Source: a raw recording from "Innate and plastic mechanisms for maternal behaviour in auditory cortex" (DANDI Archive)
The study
The authors image calcium in excitatory or inhibitory neurons of the auditory cortex of female mice while playing tones, recorded pup distress calls, or calls morphed to be faster or slower. They ask how much of the cortex's sensitivity to pup calls is innate, and how experience with pups and oxytocin affect it.

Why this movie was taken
It is one of many recordings collected to compare responses to sounds before and after co-housing with a mother and litter. Mouse NV60 (C57BL/6) is here a pup-naive virgin female at baseline; she was later co-housed during playback of slowed calls. Prototypical pup calls, those with the most common interval between syllables, were played (the session name lists 71b, j6a and 61f), but sound times are not stored. In vivo two-photon imaging, one grey panel: a calcium indicator (type not stated) in excitatory neurons, brighter as calcium rises with firing. The clip is an excerpt, raw frames 628-861 of 1220, about 0.26 s per frame, 0 to 59.14 s. A 3-frame (0.8 s) running mean and slight spatial smoothing blur brief events. Contrast is fixed; motion and bleaching are not corrected. Scale is not recorded; the picture may be rotated or mirrored. The excerpt was not chosen for its content and may be uneventful.

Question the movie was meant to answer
Do excitatory neurons in the auditory cortex of a pup-naive female change their calcium signal while prototypical pup calls are played, and if so which cells and when?

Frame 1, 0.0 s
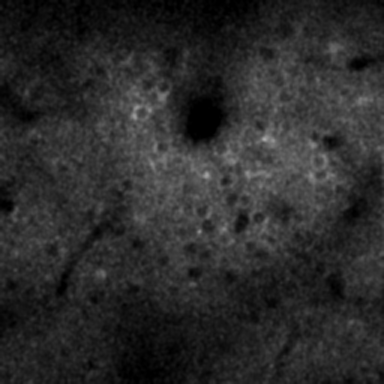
Excitatory neurons in the auditory cortex of a pup-naive female, probably in layer 2/3, are being watched as pup distress calls play. Sound-driven input from thalamus and neighbouring cortex depolarises these cells; when they spike, voltage-gated channels admit calcium, which the indicator reports as a brightening that typically outlasts the spikes by hundreds of milliseconds. In other studies, upper-layer auditory cortex responds sparsely and variably, so probably only some cells will follow any call. The test is whether cells without maternal experience already respond to the prototypical syllable rhythm.

At this moment the population looks mostly quiet, though one frame cannot separate resting calcium from indicator expression. Several somata appear as thin rings around dim nuclei, as expected when the indicator stays in the cytoplasm, clearest in a cell beside the large central vessel and a pair on its other side. Many other dim round profiles are probably nuclei of weakly labelled or unlabelled cells. The diffuse glow between them is neuropil, the pooled signal of dendrites and axons, and small bright spots are probably processes or partly sectioned somata. Blood vessels exclude the indicator, leaving the large void and narrow branching gaps; the big vessel probably also shadows tissue around it.

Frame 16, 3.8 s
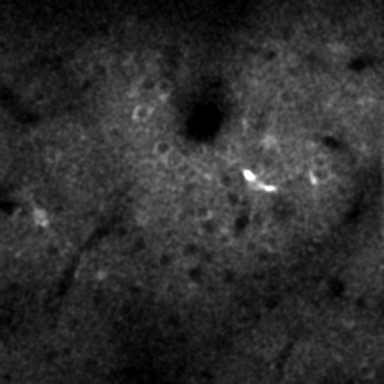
Calcium has risen steeply in a few neuronal processes while nearly all the visible somata stay quiet. The population is essentially flat until about 2.6 s. A short process below the large vessel then begins to brighten by 3.1 s, and by 3.8 s it is the brightest structure in view. Its elongated, kinked shape suggests a dendrite, probably of a pyramidal cell whose soma lies outside this plane. A burst of back-propagating spikes could open voltage-gated calcium channels along it, although a local dendritic spike would look similar.

By 3.8 s a second short process beside the ring-shaped pair and a blurrier patch far across the field have also brightened. They may be branches of one cell or separate cells sharing an input. A call could have driven them, but spontaneous activity is equally possible without sound times. The tissue also shifted slightly in depth, as the altered rings and vessel outlines show, so movement may have contributed, particularly to the two weaker signals.

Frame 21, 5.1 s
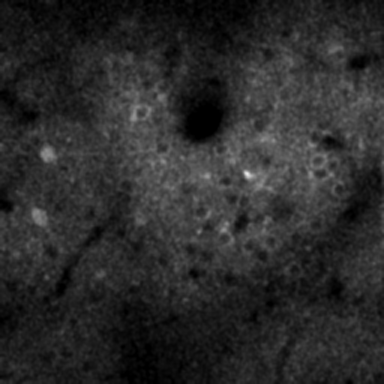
Activity now passes from the bright dendrite to two cell bodies across the field, one after the other, while the neuropil as a whole brightens with them. The blurry patch noted at 3.8 s is itself a soma with a process at each pole, so it is a separate neuron rather than a branch. Its calcium climbs by 4.1 s, peaks around 4.3-4.6 s and has largely fallen by 5.1 s, probably reflecting a short spike burst followed by calcium extrusion and buffering. Its processes light up with the soma, as expected if spikes back-propagate into dendrites.

A neighbouring soma, near baseline until about 4.3 s, is still raised at 5.1 s while the first fades. The dendrite below the large vessel dims along most of its length, leaving one bright end. These onsets are staggered by about a second, but the pooled signal of axons and dendrites rises by a few percent across almost the whole field and peaks near 4.1 s. A shared input probably reached the tissue then, perhaps a call, perhaps a spontaneous network event. The ring-shaped cells sharpen as the tissue drifts in depth, which could contribute to the fading but does not readily explain such a strong peak in one soma.

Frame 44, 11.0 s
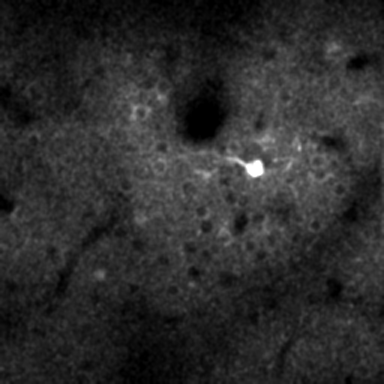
One excitatory neuron below the large vessel now fires what is probably an intense spike burst, after several seconds of near silence. Before that, the second of the two distant somata peaks around 6.1-6.4 s and is almost back to baseline by 7.2 s, while the first is already undetectable at 6.1 s. No strong transient appears from 8.2 to 9.0 s. At 10.0 s the new cell shows only a faint cytoplasmic ring around a dark nucleus; one second later its soma exceeds the display range, so the true peak is unknown. A thick dendrite toward the vessel and thin segments on both sides brighten with it, consistent with back-propagating spikes.

This soma borders the kinked process that was active at 3.8 s, yet that process stays close to baseline throughout the burst. It therefore probably belongs to another cell, although a change of depth could hide a shared branch. Slight depth drift may have helped reveal the soma, but neighbouring cells do not brighten similarly. Whether a call drove the burst remains unknown.

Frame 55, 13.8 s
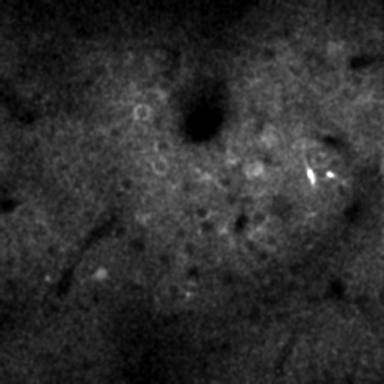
The neuron below the large vessel has stopped its burst and is clearing calcium, while activity reappears beside the ring-shaped pair. Its dendrites are still bright at 11.5 s but mostly fade by 12.0 s, whereas its soma stays beyond the display range until about then, falls to a partial ring around the nucleus by 12.8 s and is only a faint patch at 13.8 s. Thin dendrites have more membrane per volume, so pumps probably empty them faster, although depth drift could also hide them.

Near the pair, a compact spot brightens by 12.0 s with a weak elongated neighbour, nearly disappears by 13.3 s, then returns at 13.8 s as the neighbour flares along with a thin process. Their repeated co-activation suggests branches of one neuron or shared input, possibly including the process active at 3.8 s. Depth movement may modulate them, but the local flare suggests renewed spiking or dendritic calcium entry. Whether calls set this recurrence is unknown.

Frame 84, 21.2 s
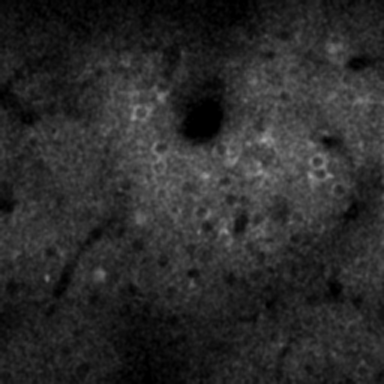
The two processes beside the ring-shaped pair go through another calcium transient and then fall quiet, while two distant somata are briefly active. The flare that began at 13.8 s peaks near 14.3 s, together with a weak return of the kinked dendrite below the large vessel and a rise of a few percent in the neuropil. This resembles a weaker version of the event about ten seconds earlier, so a shared input may have recurred. Both processes then fade and are near baseline at about 16.4 s, when the second of the two distant somata, last active at 6.1-6.4 s, is bright again. It is only a faint ring by 17.4 s, consistent with a short burst, and flickers weakly near 19.2 s.

At about 17.4-17.9 s the two processes flare together again, but the compact one now outshines the elongated one. Shared spikes could invade the branches unequally, or separate cells could share an input. A similar depth shift accompanies both flares and may exaggerate them. A round soma beside the long narrow vessel also brightens at 14.3 and 17.9 s, in step with the compact process. The neuron that burst at 11 s rises weakly near 20.0 s. Most somata stay at baseline, so any shared event shows mainly in neuropil and a few processes.

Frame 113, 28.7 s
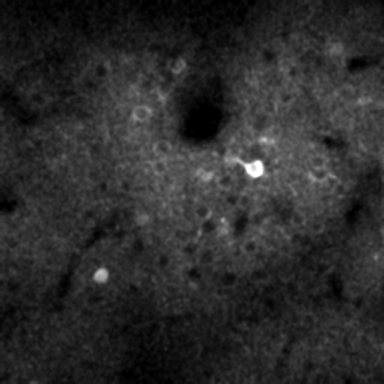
Two separate episodes fill this interval: a brief shared event near 24.5 s, then an intense burst in one neuron at 28.7 s. From about 24.1 s the kinked dendrite below the large vessel brightens again, the field-edge soma active at 4.3 s returns weakly at 24.6 s, and the neuropil rises by a few percent over nearly the whole field. These are much the same elements as near 4 s, and a weaker set rose near 14.3 s, so a common input seems to recur about every ten seconds. Regular playback would explain that, but so would another slow rhythm.

At 28.7 s the neuron of 11.0 s exceeds the display range again and its dendrite toward the vessel lights up, consistent with back-propagating spikes. The kinked dendrite stays at baseline during this burst, and the soma stayed at baseline during the dendrite's event, so they are probably different cells.

The round soma beside the narrow vessel fires twice: it peaks at 26.9 s, falls by 27.9 s, then rises again to 28.7 s. At 28.1-28.4 s it shows a clear cytoplasmic ring around a darker nucleus, so the indicator is excluded from its nucleus and the filled look at other times comes from the plane cutting above or below it. Most other somata remain quiet.

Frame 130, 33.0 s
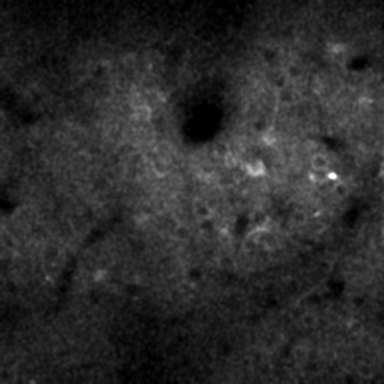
The neuron below the large vessel stays strongly active a little longer, then clears its calcium in the same order as after its first burst. Its soma fills beyond the display range through 30.2 s, and the dendrite toward the vessel is lit farthest at 29.4 s, consistent with spikes still invading it. The dendrite mostly fades by 30.7 s, as the dark nucleus re-emerges; the soma falls sharply by 31.5 s and remains only modestly raised at 33.0 s. This repeat supports faster clearance in thin dendrites.

Two other cells have brief transients at the start. A soma on the far side of the large vessel, invisible before 28.4 s, peaks near 28.9 s and is gone by about 30 s. The round soma beside the narrow vessel ends its second transient, falling from 28.9 s to near baseline by about 31 s, which is the course of a short burst rather than of sustained firing.

At 33.0 s the compact process beside the ring-shaped pair flares abruptly, its partner more weakly. Thin processes appear and the ring beside the vessel blurs, so depth movement again coincides, though new calcium entry probably contributes. Most somata remain quiet, with no population-wide response.

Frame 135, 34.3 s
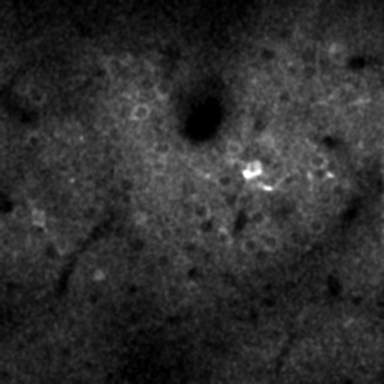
Two neighbouring structures below the large vessel become active, one after the other. The neuron that burst at 28.7 s fires again before it has fully cleared its calcium: its ring strengthens from about 33.3 s, peaks near 34.0 s and is already easing at 34.3 s, with a dimmer nucleus inside. The kinked dendrite beside it starts later, from about 33.8 s, and is still rising at 34.3 s, with a thin extension toward the ring-shaped pair. Its upper segment overlaps the edge of the soma, which is probably why one side of that cell looks brightest. The same dendrite stayed dark while this soma was saturated at 11 s and 29 s, so they are probably separate cells rather than parts of one.

The field-edge soma beyond the narrow vessel, with its two processes, also reappears at 34.3 s. It was active with this dendrite near 4 s and 24.5 s, so this is a third joint event, and the neuropil is rising too. Meanwhile the compact process beside the pair stays bright to about 33.5 s, then fades as nearby rings sharpen; refocusing and calcium clearance may both dim it. Most other cells remain quiet.

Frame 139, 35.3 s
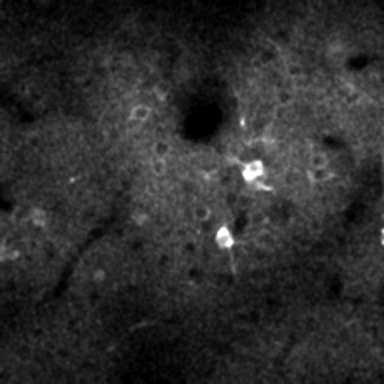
Several excitatory neurons become active within about a second and the neuropil brightens with them, the closest thing to a shared response so far. A cell farther below the large vessel is only a faint ring until 34.8 s, strengthens by 35.1 s and is intensely bright at 35.3 s. A thin process lights up with it, consistent with a spike burst invading a dendrite.

The neuron nearer the vessel dims to 34.8 s, then refills by 35.1 s as its vessel-side dendrite brightens, so it probably fires a second burst. The kinked dendrite beside it is at its peak just when the soma's ring is weakest, and its upper segment overlaps that soma, giving the impression of uneven filling. These opposite courses favour two cells.

The field-edge soma peaks near 34.8 s and fades, so it had a real transient, again alongside this dendrite. A spot beside the vessel and patches at both field edges also brighten. The neuropil rises by a few percent near 34.7 s, the fourth such rise at roughly ten-second spacing, and before the main focus shift. Regularly timed input, perhaps playback, would explain this, but onsets are staggered, the farther neuron did not join earlier rises, and most somata stay quiet.

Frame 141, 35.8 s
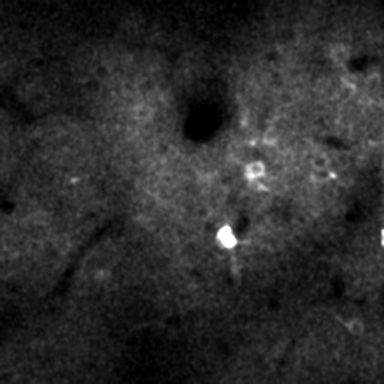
The two bursting neurons now part ways: the cell farther below the large vessel keeps accumulating calcium while the one nearer the vessel starts to clear it. The farther soma fills steadily until even its dimmer interior exceeds the display range at 35.8 s, so firing probably continued past 35.3 s, although indicator lag and the running mean could prolong the rise. Its thin process does not brighten further.

The nearer neuron is still bright at 35.6 s, then drops within one frame to a ring around its nucleus, and its vessel-side dendrite disappears. That fits spiking having stopped, but the fall is steep and coincides with a focus shift that blurs the rings beside the vessel, so movement probably exaggerates it. The compact process beside the pair flares at the same moment, again with a depth shift, which makes a purely neural reading of its recurrences less secure. The patch at the field edge nearest the pair stays bright, while those at the opposite edge fade. The cluster is thus breaking up cell by cell.

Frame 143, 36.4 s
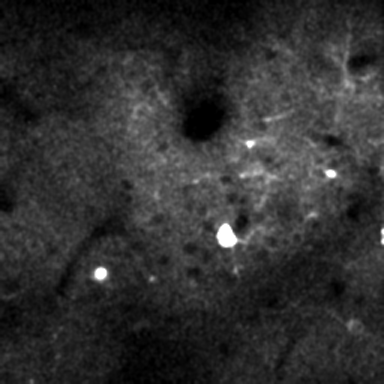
The tissue has moved to a different depth, so apparent activity now mixes calcium with focus. The nearer neuron's ring blurs at 36.1 s and is gone by 36.4 s, replaced by a thin horizontal process, while nearby rings fade and new dark round profiles appear. That loss therefore mostly reflects the plane leaving its soma, and says little about calcium clearance.

The farther neuron stays beyond the display range throughout, so its calcium remains high, though whether it is still spiking cannot be told. Its side dendrite becomes traceable farther, while the lower one thins.

The round soma beside the long narrow vessel goes from near baseline to saturated within 0.6 s. It has been faintly visible there all along and fired at 26.9 and 28.7 s, so this is probably a new and stronger burst rather than a cell merely entering focus, although the depth shift may sharpen the rise. The compact process near the pair and a spot beside the large vessel brighten alongside it. Fine branches also emerge elsewhere, so the coincidence at this moment is not good evidence for a synchronous call response.

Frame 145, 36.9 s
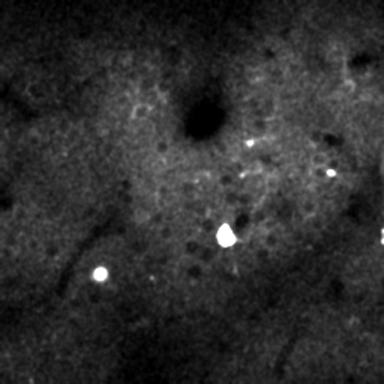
The tissue is drifting back toward its earlier depth, and this helps separate neurons with genuinely high calcium from structures that only came into focus. Rings beside the large vessel and around the pair re-emerge by 36.9 s, while the fine branches, the vertical process near the field edge and the faint soma far below the pair fade together. Their earlier appearance was therefore probably mostly a focus effect.

The farther neuron's soma stays beyond the display range, as does the round cell beside the narrow vessel. That cell was faint before the shift and stays bright as the plane returns, which strengthens the case for a real burst, though the return is incomplete. The farther neuron's side dendrite shrinks to a stub, through refocusing, faster dendritic clearance or both.

The compact process by the pair also stays bright as the rings return, unlike at 33.5-34.3 s, which favours raised calcium there. The nearer neuron shows only a small spot and faint arc, with no clear new burst.

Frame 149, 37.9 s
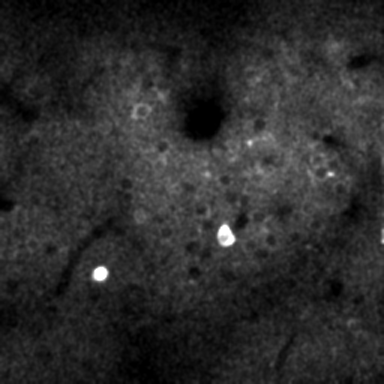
The neuron farther below the large vessel is starting to clear calcium after about two seconds at or beyond the display limit. Its soma stays filled through 37.4 s, a slightly dimmer interior appears by 37.6 s, and by 37.9 s a greyer centre, probably the nucleus, sits within a bright rim. Firing has probably slowed or stopped. Its lower dendrite is traceable at 37.1-37.4 s and then vanishes; clearance may contribute, but the plane is also still moving.

The round cell beside the narrow vessel stays saturated even as the rings near the large vessel and around the pair fully sharpen. That strengthens the case for a real, prolonged calcium rise, though saturation hides any early decay.

The compact process by the pair shrinks and dims steadily as those rings return, as does the spot beside the vessel. Its persistence at 36.9 s was therefore weaker evidence for raised calcium than I suggested. No new cells clearly join, so the cluster is subsiding.

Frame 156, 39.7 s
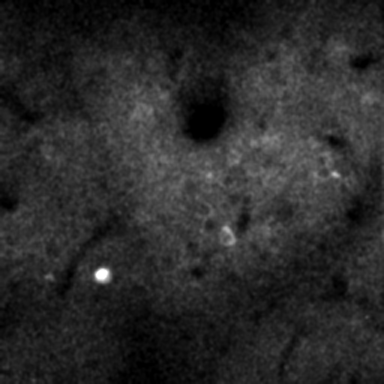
The neuron farther below the large vessel is now clearing its calcium, probably because its firing has stopped. Its bright rim thins steadily from 37.9 s and is well within the display range by 39.2 s, leaving a modest ring around a dark nucleus at 39.7 s. Most of this fall occurs while the ring beside the vessel stays sharp, so pumps and buffers, rather than defocus, probably account for it.

The round cell beside the narrow vessel stays saturated, with only one margin softening by 39.7 s. Its calcium has outlasted its neighbour's, through sustained spiking or slow extrusion. Indicator leaking into the nucleus, where signals often decay slowly, is an unlikely cause, because this cell showed a dark nucleus at 28.1-28.4 s.

The distant soma that was active at 6.1 and 16.4 s rises weakly to about 38.7 s and fades by 39.7 s, while a short process near the opposite edge brightens briefly around 38.7 s. The compact process by the pair dims, then returns at 39.4-39.7 s as the vessel-side ring blurs, again implicating depth drift. No population-wide call response appears.

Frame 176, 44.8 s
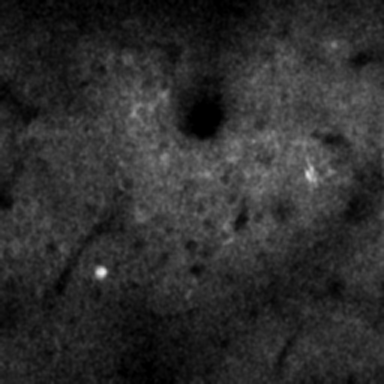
The round cell beside the narrow vessel finally brings its calcium down, some eight seconds after this burst began. It stays saturated through about 43.0 s, shrinks by 44.0 s and is within the display range at 44.8 s. The decline begins while the ring beside the large vessel is still sharp, so it is probably real clearance, although a focus shift may steepen the last step. The slow course fits prolonged firing or slow extrusion; its centre looks filled because the plane seems to miss the nucleus seen at 28 s. The farther neuron, by contrast, is near baseline by about 41 s.

From about 41.5 to 44.0 s, rings and dark nuclei are well focused across the field yet no soma newly bursts, so this is a genuinely quiet stretch. At 44.8 s the elongated process beside the ring-shaped pair flares abruptly with a thin extension, while its compact partner stays weak, so the two do not always share input or spikes. The neuropil rises again by a few percent, about ten seconds after the previous rise. The kinked dendrite barely stirs and the field-edge soma stays dark. The vessel-side ring blurs and the tissue slips sideways here, so this return is less secure than the earlier ones.

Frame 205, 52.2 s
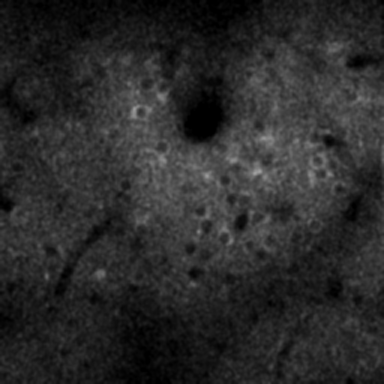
The round cell beside the narrow vessel fires again before its calcium has fully returned to baseline. Its soma dims through 46.1 s to a grey disc at 47.4 s, rises from about 47.6 s, is saturated near 48.1-48.4 s, then fades through 49.7 s to a faint patch by 50.9-52.2 s. This last fall occurs while neighbouring rings and dark nuclei stay sharp, so pumps and buffers probably account for most of it. Clearance within about three seconds argues against unusually slow extrusion: the earlier eight-second plateau more likely reflected prolonged firing, though saturation hides both peaks.

The compact process beside the ring-shaped pair flares in the same moments, as it did with this cell near 14.3, 17.9 and 36.3 s. Shared input could link them. The pair's rings blur slightly, so depth drift may add to the flare, but the process stayed weak at 44.8 s during a larger blur, so drift alone does not explain it. The elongated process is gone by 46.1 s. The neuron below the large vessel that burst earlier rises weakly around 51-52.4 s. By 52.2 s many other somata are well focused but at rest, and there is no population-wide response.

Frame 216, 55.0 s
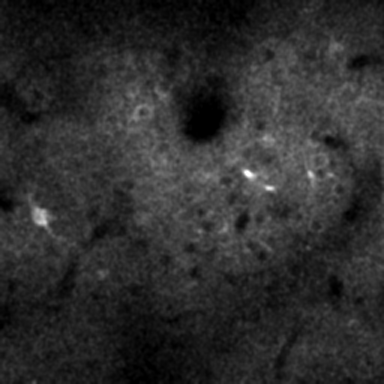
A small group of excitatory neurons becomes active almost together, ending a quiet stretch that lasts until about 54.0 s. A soma at the field edge, beyond the narrow vessel, is undetectable at 54.0 s but clear by 54.5 s, with a slightly dimmer interior and a process at each pole. It is brighter and filled at 55.0 s. Spikes probably drive this calcium rise and invade both processes. Neighbouring rings and the vessel are still sharp at 54.5 s, so defocus does not readily explain its onset.

The kinked dendrite below the large vessel brightens alongside it and becomes two intense segments by 55.0 s. The elongated process beside the ring-shaped pair also strengthens, but the rings have softened by then, so depth drift may exaggerate these late gains.

The field-edge soma and this dendrite have now risen together four times, near 4, 24.5, 34.7 and 55 s, with a weaker dendritic rise at 14.5 s. The neuropil rises by a few percent each time, and also at 44.8 s, so the spacing stays close to 10.2 s. Such regularity favours a repeated external trigger, possibly the playback, over irregular spontaneous activity, although sound times are needed to show it. The round cell near the narrow vessel does not join, and most somata stay quiet.

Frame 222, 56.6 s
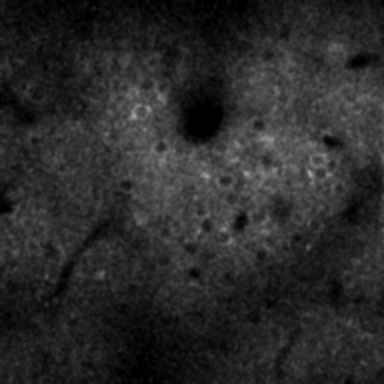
The small active group falls silent again, and its members clear calcium at different rates. The field-edge soma starts fading right after 55.0 s and loses its two processes by about 55.6 s. It is a weak patch at 55.8 s and barely detectable by 56.1 s, probably because a short spike burst has ended and pumps are extruding the calcium. The plane also returns toward its earlier depth, with the narrow vessel and nearby dark nuclei sharpening from about 55.8 s, so refocusing probably hastens the last part of the fall.

The dendrite below the large vessel outlasts it: its farther segment fades first, while the end nearer the vessel stays bright to 55.8 s and is a faint spot by 56.6 s. Loss of all but one end also occurred around 5.1 s, which supports the same process being active again. The elongated process beside the pair stays bright at 55.6 s as the pair's rings re-emerge, so calcium entry probably contributed there after all. By 56.6 s the somata are well focused and quiet.

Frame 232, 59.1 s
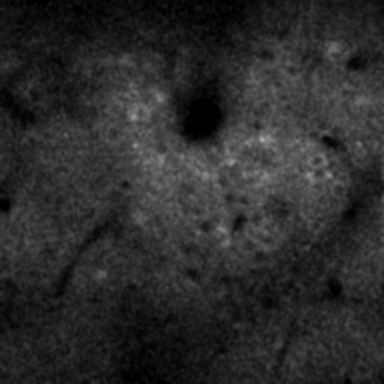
The excitatory neurons stay near rest to the end of the excerpt, so the group active at 54.5-55.8 s does not fire again visibly. The dendrite below the large vessel remains only a faint spot, the field-edge soma beyond the narrow vessel stays undetectable, and the round cell beside that vessel is a dim, steady patch. A partial ring farther below the large vessel, probably the neuron that burst at 35 s, strengthens slightly on one side around 58.4-58.6 s, and a patch at the opposite field edge brightens weakly. Both changes are small, and dark nuclei come and go as the plane drifts, most clearly at 59.1 s, so they are weak evidence for spiking. Silence here also fits a ten-second rhythm, since only four seconds have passed since the last event.

Over the minute, most strong somatic bursts came at irregular times in a few neurons, which fits the sparse firing known in upper auditory cortex. A second pattern was regular: neuropil, the kinked dendrite and a few partners rose about every ten seconds. That is what repeated calls might produce, but without sound times the link remains a hypothesis.

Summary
Excitatory neurons in auditory cortex spike when synaptic input depolarises them. Calcium then enters through voltage-gated channels and is cleared by pumps and buffers, and the indicator reports this as a slower rise and fall. Two patterns overlap in this minute. A few neurons burst strongly at irregular times: one below the large vessel at about 11, 28.7-30.2 and 33.5-35.6 s, its dendrites dimming before its soma; a farther one at 35.3-37.6 s; and a round cell beside the narrow vessel at 14.3, 17.9, 26.9, 28.7, 36.3-43 and 48.2 s. A distant soma fired at 6.3, 16.4 and 38.7 s. The other pattern is regular: neuropil over almost the whole field rose by a few percent near 4.1, 14.3, 24.4, 34.7, 44.8 and 55.2 s. A kinked dendrite below the large vessel rose with it, barely at 44.8 s, and a field-edge soma joined at four of the six. This dendrite probably belongs to a different cell from the bursting neuron it touches. Most somata stayed near rest, and depth drift blurred weaker events.

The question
The movie answers this partly. Excitatory neurons in this pup-naive female do change their calcium during the recording, and six small, widespread neuropil rises come about 10.2 s apart. The neuropil, kinked dendrite, field-edge soma (4.3, 24.6, 34.8, 55.0 s) and elongated process beside the ring-shaped pair (strongest at 14.3 and 45 s) are therefore the best candidates for call-driven signals. The strongest somatic bursts (11.0, 28.7, 35.3-37.6, 36.3-43 s) do not share one phase of this rhythm, so they look spontaneous or unreliable. Because sound times are missing, the rhythm cannot be tied to calls, and four other recordings in the dataset showed no clear ten-second rhythm. Brief responses may also be hidden by smoothing and depth drift, so quiet somata do not prove insensitivity.

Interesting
1. The ten-second rhythm has a fixed spacing, and image sharpness and sideways motion do not share it. It could be evoked by regularly repeated calls. It could also be movement or arousal triggered by sound, since tones can elicit whisker twitches and whisking is represented in auditory cortex [PMC13326863]. I am confident of the rhythm but not of its cause. Aligning all 1220 frames to the stimulus log, with silent trials and face or pupil video, would test it.

2. The round cell held saturated calcium for over six seconds, yet cleared its 48.2 s transient in about three. Its nucleus was dark at 28.1-28.4 s, which argues against indicator leaking into it, so prolonged firing is the likelier cause. Unsaturated raw traces and targeted electrical recording would test it.

3. A few cells gave very strong bursts while most stayed quiet. In another study about 5% of upper-layer auditory cortex neurons burst reliably to a trained sound, and such bursts were largely absent in untrained mice [PMC7459331]. Bursts in this naive female may therefore be unrelated to the calls; confidence is low. Comparing burst timing across calls and silence, before and after co-housing, would test it.

